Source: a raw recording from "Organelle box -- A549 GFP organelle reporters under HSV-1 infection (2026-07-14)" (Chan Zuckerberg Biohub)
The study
Live A549 human lung adenocarcinoma cells, each well carrying one GFP-tagged organelle marker, were left uninfected or infected with mCherry-tagged herpes simplex virus 1 (HSV-1) at MOI 3 and imaged on a spinning-disk confocal every 3 h.

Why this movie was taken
It is one of 18 uninfected control fields for this marker (wells A3, B3), to compare with 32 infected fields (C3, D3); this is well B3. Top left: GFP, labelled ATG101 (autophagosome formation sites), but the name is doubtful: the pattern matches EDC4 (P-bodies) on the archive's other plates, so two lines may have been swapped. Top right: label-free phase, one plane. Bottom left: virus mCherry, one plane; no virus was added here. Bottom right: Hoechst (DNA), one plane. Seven frames, 0 to 18 h after virus was added to the infected wells; 0.351 µm per pixel. GFP is a maximum projection that may not span the whole cell depth. Fluorescence is shown at gamma 0.7 with fixed contrast; the brightest parts can saturate. There is no correction for bleaching, drift or focus. Cells can move, divide or detach unseen between frames.

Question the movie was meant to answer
Without virus, do the GFP pattern, the cells and their nuclei change over 18 h, and if so how?

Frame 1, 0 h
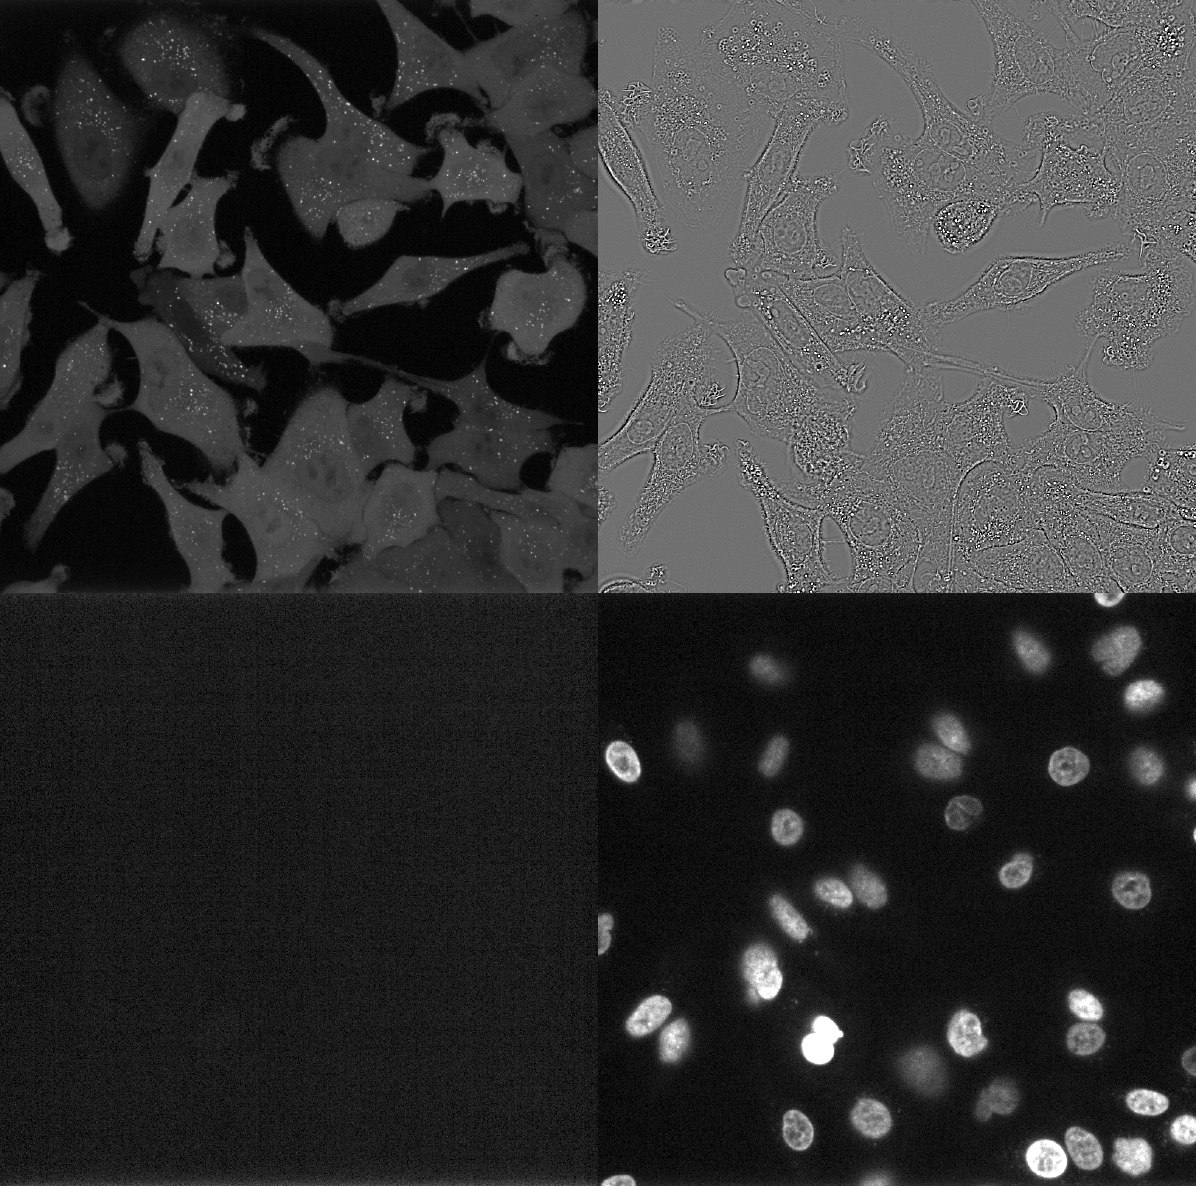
These A549 cells are an uninfected baseline: carcinoma cells derived from alveolar epithelium that crawl, make contacts and divide while turning over their cytoplasm and mRNA. The GFP marker forms many small foci over a diffuse cytoplasmic pool. If it is ATG101, a subunit of the ULK1 autophagy-initiation complex, the foci would be sites where autophagosomes begin. If it is EDC4, a scaffold of the decapping machinery, they would be P-bodies, condensates holding untranslated mRNA and decay factors. Discrete dots over a soluble pool fit either, so the frame cannot settle the name. HSV-1 is known to alter both autophagy and host mRNA decay, so this well shows what time in culture does without virus.

At 0 h the cells are subconfluent, most of them spread or elongated, with ruffled, irregular ends that suggest active edges, and focus number varies from cell to cell. Most nuclei are smooth interphase ovals with dark areas that are probably nucleoli; some dim, blurred ones probably lie out of the single Hoechst plane. One intensely bright, two-lobed body is probably a dying cell's condensed chromatin, although late mitosis is possible. One rounded cell has a weakly stained, creased nucleus and may be stressed or loosely attached. The mCherry channel shows no cell-shaped signal, as expected without virus.

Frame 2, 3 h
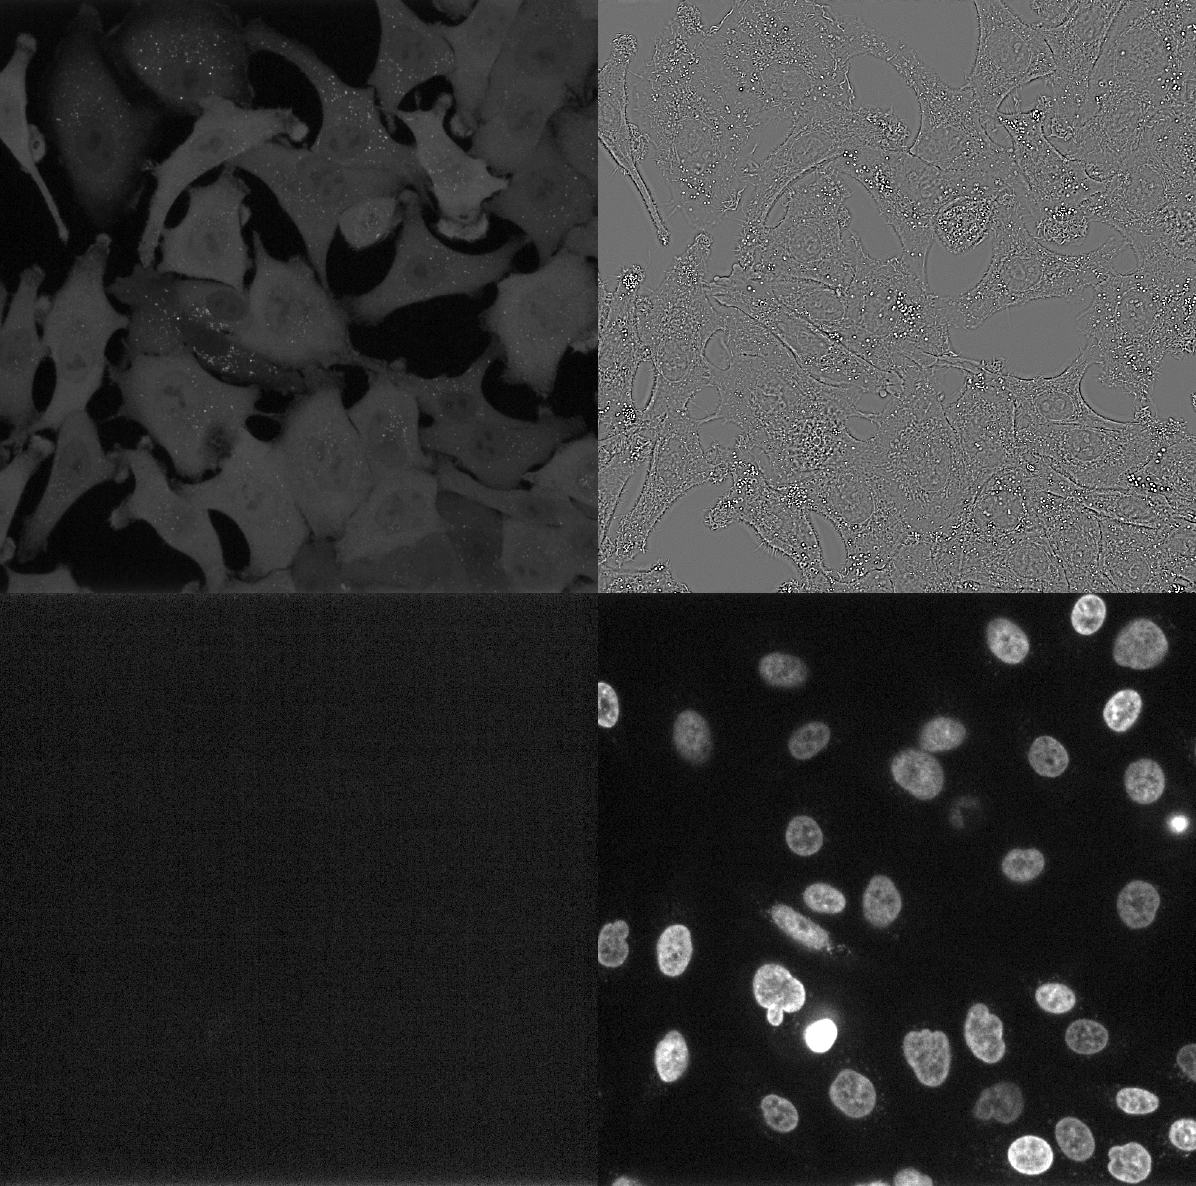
The uninfected cells are spreading and closing gaps: many are broader and flatter, the clumped ruffled ends have mostly smoothed, and new contacts bridge former spaces, raising cell cover from about 62% to 77% of the field. This may be recovery from handling at the start. The marker's foci are fewer and fainter in most cells, down to about a third per cell area, though a dim elongated cell near the centre keeps a bright cluster. If the foci are P-bodies, fewer mRNPs may be condensed as stress eases; if ATG101, fewer autophagosomes may be starting. The diffuse pool has dimmed too, but only by about a fifth, so thinner cells, bleaching or a focus shift could explain part of the loss.

Nuclei look larger and many on the sparse side are sharper, consistent with flattening but also with better focus. One is clearly lobed with a small bud, probably the unstable chromosomes of a carcinoma line. The bright condensed body persists as one compact mass, which favours death over late mitosis; it fills a round, marker-poor patch within a spread neighbour, so the corpse is lying against that cell or being engulfed by it. A second, smaller condensed nucleus is visible near the field's edge. The rounded cell remains, but its Hoechst signal has nearly gone, through chromatin loss or leaving the plane. Apart from a barely detectable patch over the condensed body, probably bleed-through or autofluorescence, the mCherry channel stays empty.

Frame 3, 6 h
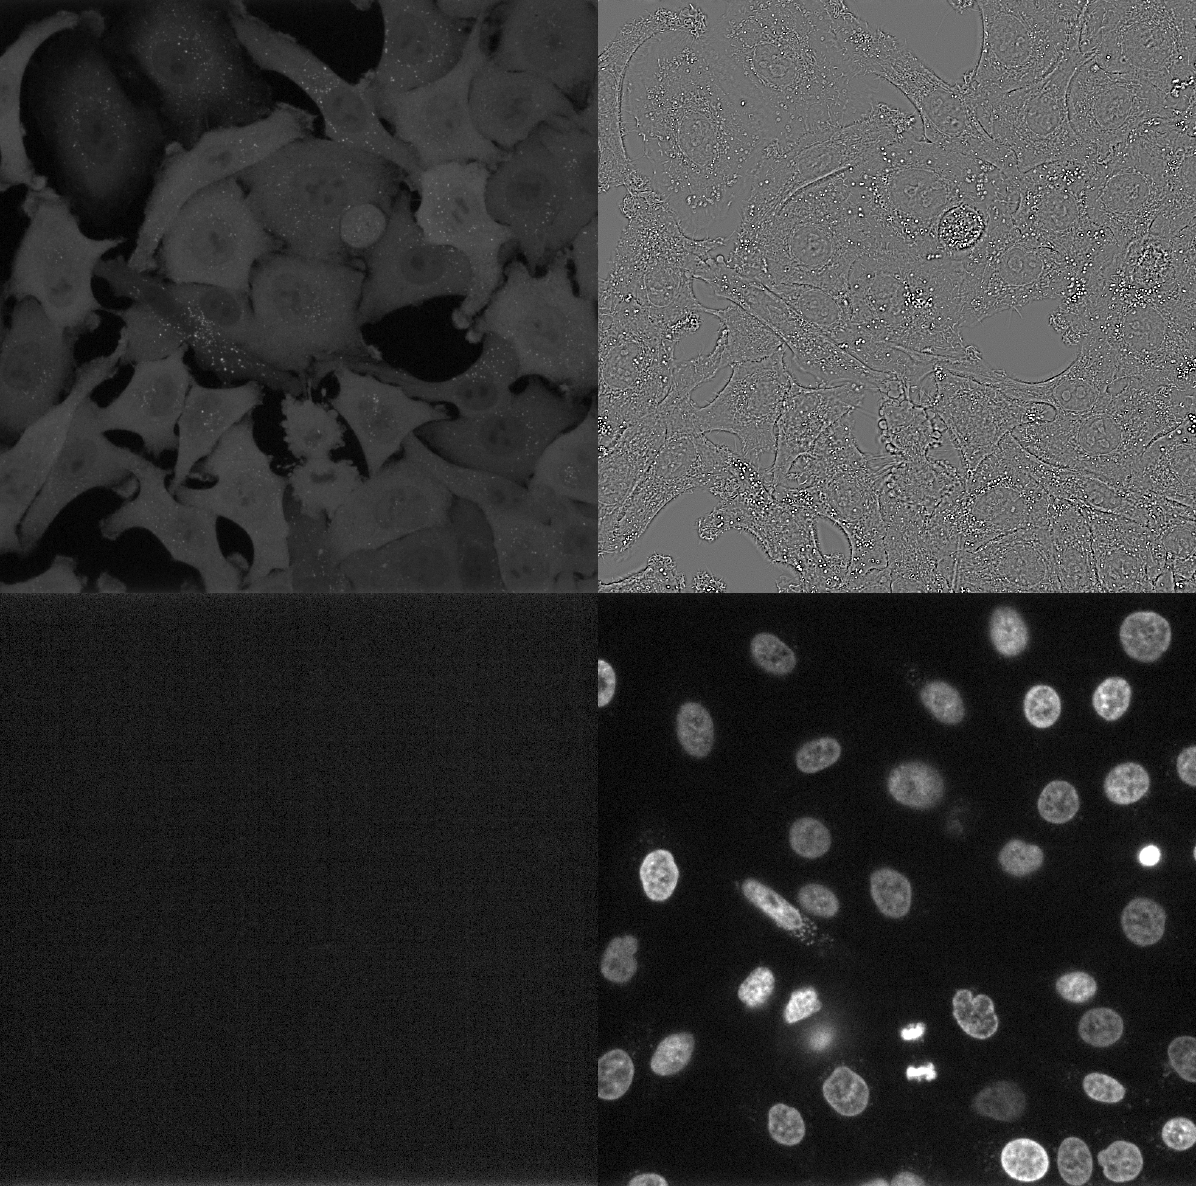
The uninfected cells are dividing, so this culture is still cycling. The cell that held a large notched nucleus at 3 h now has two compact, parallel chromatin bars about 14 µm apart. Its contracted body has a blebbed edge and a narrowed waist, which fits late anaphase or telophase with cytokinesis under way. Nearby, the cell with the lobed, budded nucleus has probably divided too: two smaller cells with bright, angular nuclei now occupy its place, as if their chromatin were still decondensing. A lobed nucleus therefore probably did not block mitosis, and the bud's fate is unseen.

Elsewhere cells keep spreading and closing gaps, while marker foci remain sparse. The elongated cell keeps its cluster, but Hoechst puncta beside its nucleus have multiplied in about the same region. Only about a quarter of these puncta coincide with a GFP dot, so a few of the dots could be autofluorescent lysosomes, while most are probably marker.

The condensed body is now dim and blurred, probably lifted out of plane. The rounded cell is more compact and almost without Hoechst signal, probably dying. The mCherry channel stays empty.

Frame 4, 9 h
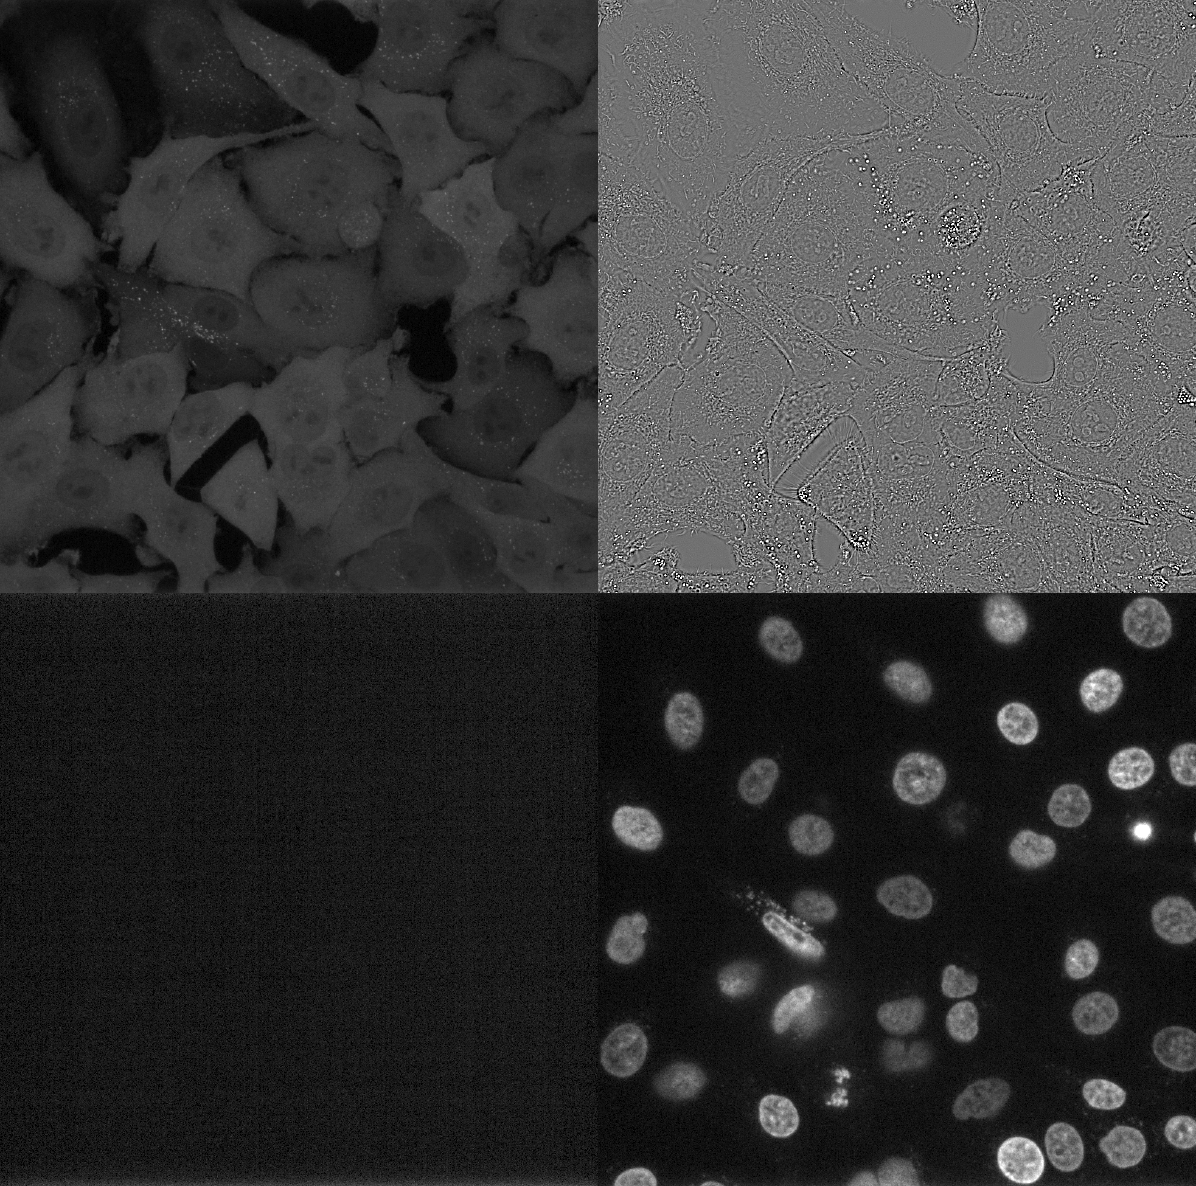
The uninfected culture keeps dividing and closing its gaps. The cell in anaphase or telophase at 6 h has become two spread daughters with dim, decondensed nuclei, one deeply notched, so it exited mitosis and re-adhered within 3 h. The neighbouring heart-shaped nucleus is replaced by two small ones, probably a division completed unseen, although a nucleus splitting without mitosis is possible. Another nucleus has become two ragged chromatin clumps about 8 µm apart in an angular cell. This may be an abnormal mitosis, but the cell has not rounded, so fragmentation in death remains open.

Marker foci stay sparse and small. In the elongated cell, Hoechst puncta have shifted to the other end and flank of the nucleus and still share a region with its GFP cluster, although most puncta lack a matching GFP dot. Shared perinuclear crowding of two different structures could explain this as well as autofluorescent lysosomes.

The rounded cell has little Hoechst signal but still holds GFP about 40% brighter than the surrounding sheet, so if it is dying it has not yet obviously leaked its cytoplasm. A shrunken granular cell keeps an intensely condensed nucleus, probably apoptotic, so some death occurs without virus. The mCherry channel stays empty.

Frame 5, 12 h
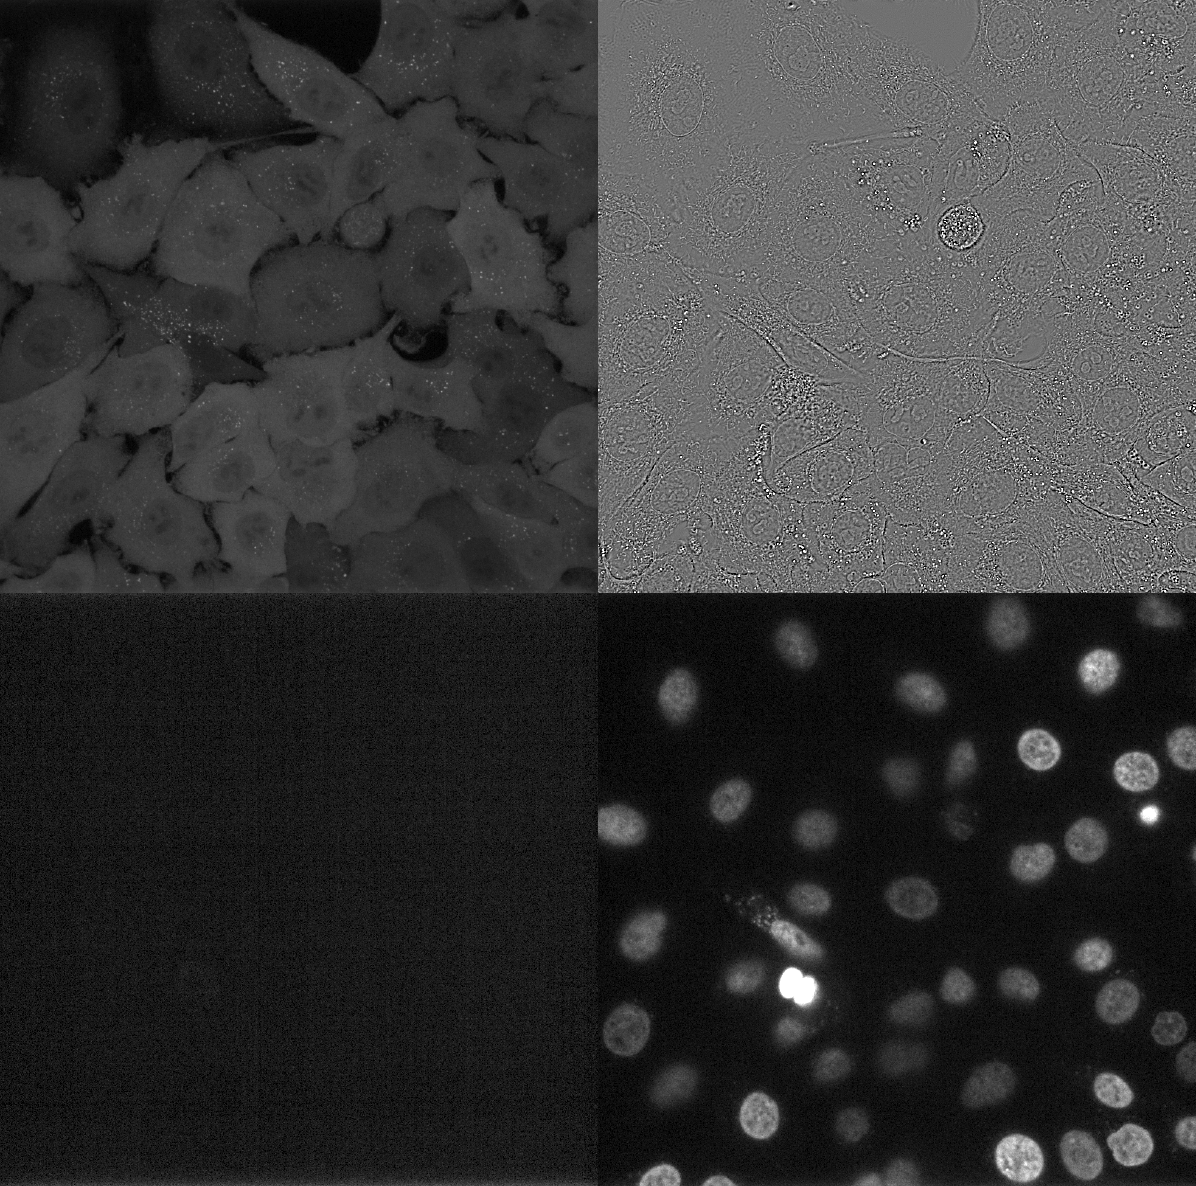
The uninfected cells keep dividing, and three nuclei or chromatin pairs resolve into likely daughters. The broad cell beside the rounded one has been replaced by two smaller cells, each with one small, dim nucleus, so it probably divided unseen. The two small nuclei that replaced the heart-shaped one have moved to about 22 µm apart, each apparently in its own cell, which favours division over nuclear splitting. The ragged chromatin clumps are gone and two intact nuclei sit in neighbouring cells there, which favours late mitosis over fragmentation. Spreading cells have closed the slot beside them and filled most other gaps.

Marker foci look more numerous in several cells, about half as many again per cell area, perhaps renewed assembly. Focus has shifted, however: nuclei are at their blurriest here.

The rounded cell's GFP has begun to fall, from about 40% to about 20% brighter than the sheet, consistent with slow loss of its cytoplasm.

A saturated two-lobed chromatin body has appeared, probably the earlier dead body, hazy at 9 h, returning to plane; a new death is possible. A barely visible mCherry patch at its position, like the one over the dead body at 3 h, is probably bleed-through or autofluorescence rather than virus.

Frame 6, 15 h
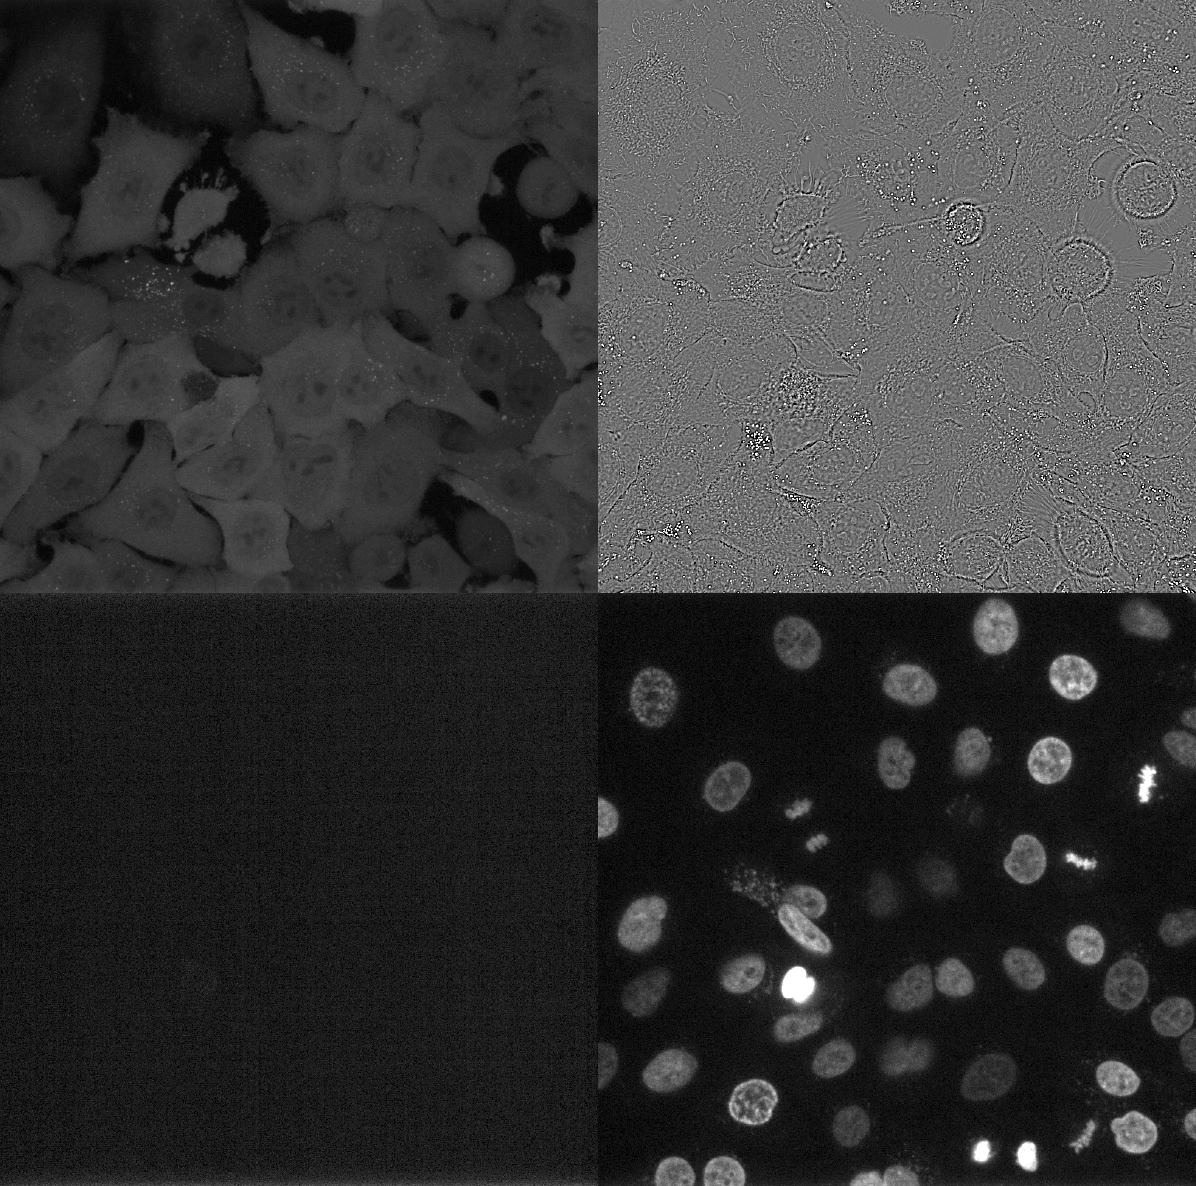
The uninfected culture is in a burst of mitosis, so its cells are still cycling despite crowding. Three cells have rounded with chromatin in narrow, ragged plates, fitting late prometaphase or metaphase. Beside the elongated cell, another has chromatin bars about 13 µm apart and a pinched, blebbing body, placing it in late anaphase or telophase. A fifth has probably just divided: two compact chromatin masses replace one bright nucleus. The large oval nucleus has given way to two dim ones in separate cells, probably an unseen division. Mitotic rounding has reopened gaps, with spikes around the pinched cell that are probably retraction fibres.

Mitotic cells differ in their foci. One rounded cell keeps several bright foci around its chromatin plate, while the other two plate cells and the new daughters have almost none. P-bodies in other human cells disassemble before mitosis and reform during late cytokinesis (PMC3534667), so the retained foci mean that dispersal here is incomplete, or that these dots are not all P-bodies. Foci are sparse again elsewhere, so the 12 h increase was brief, whether from assembly or focus.

The saturated dead body and its faint mCherry patch stay put; the smaller condensed nucleus has disappeared, through detachment or leaving the plane.

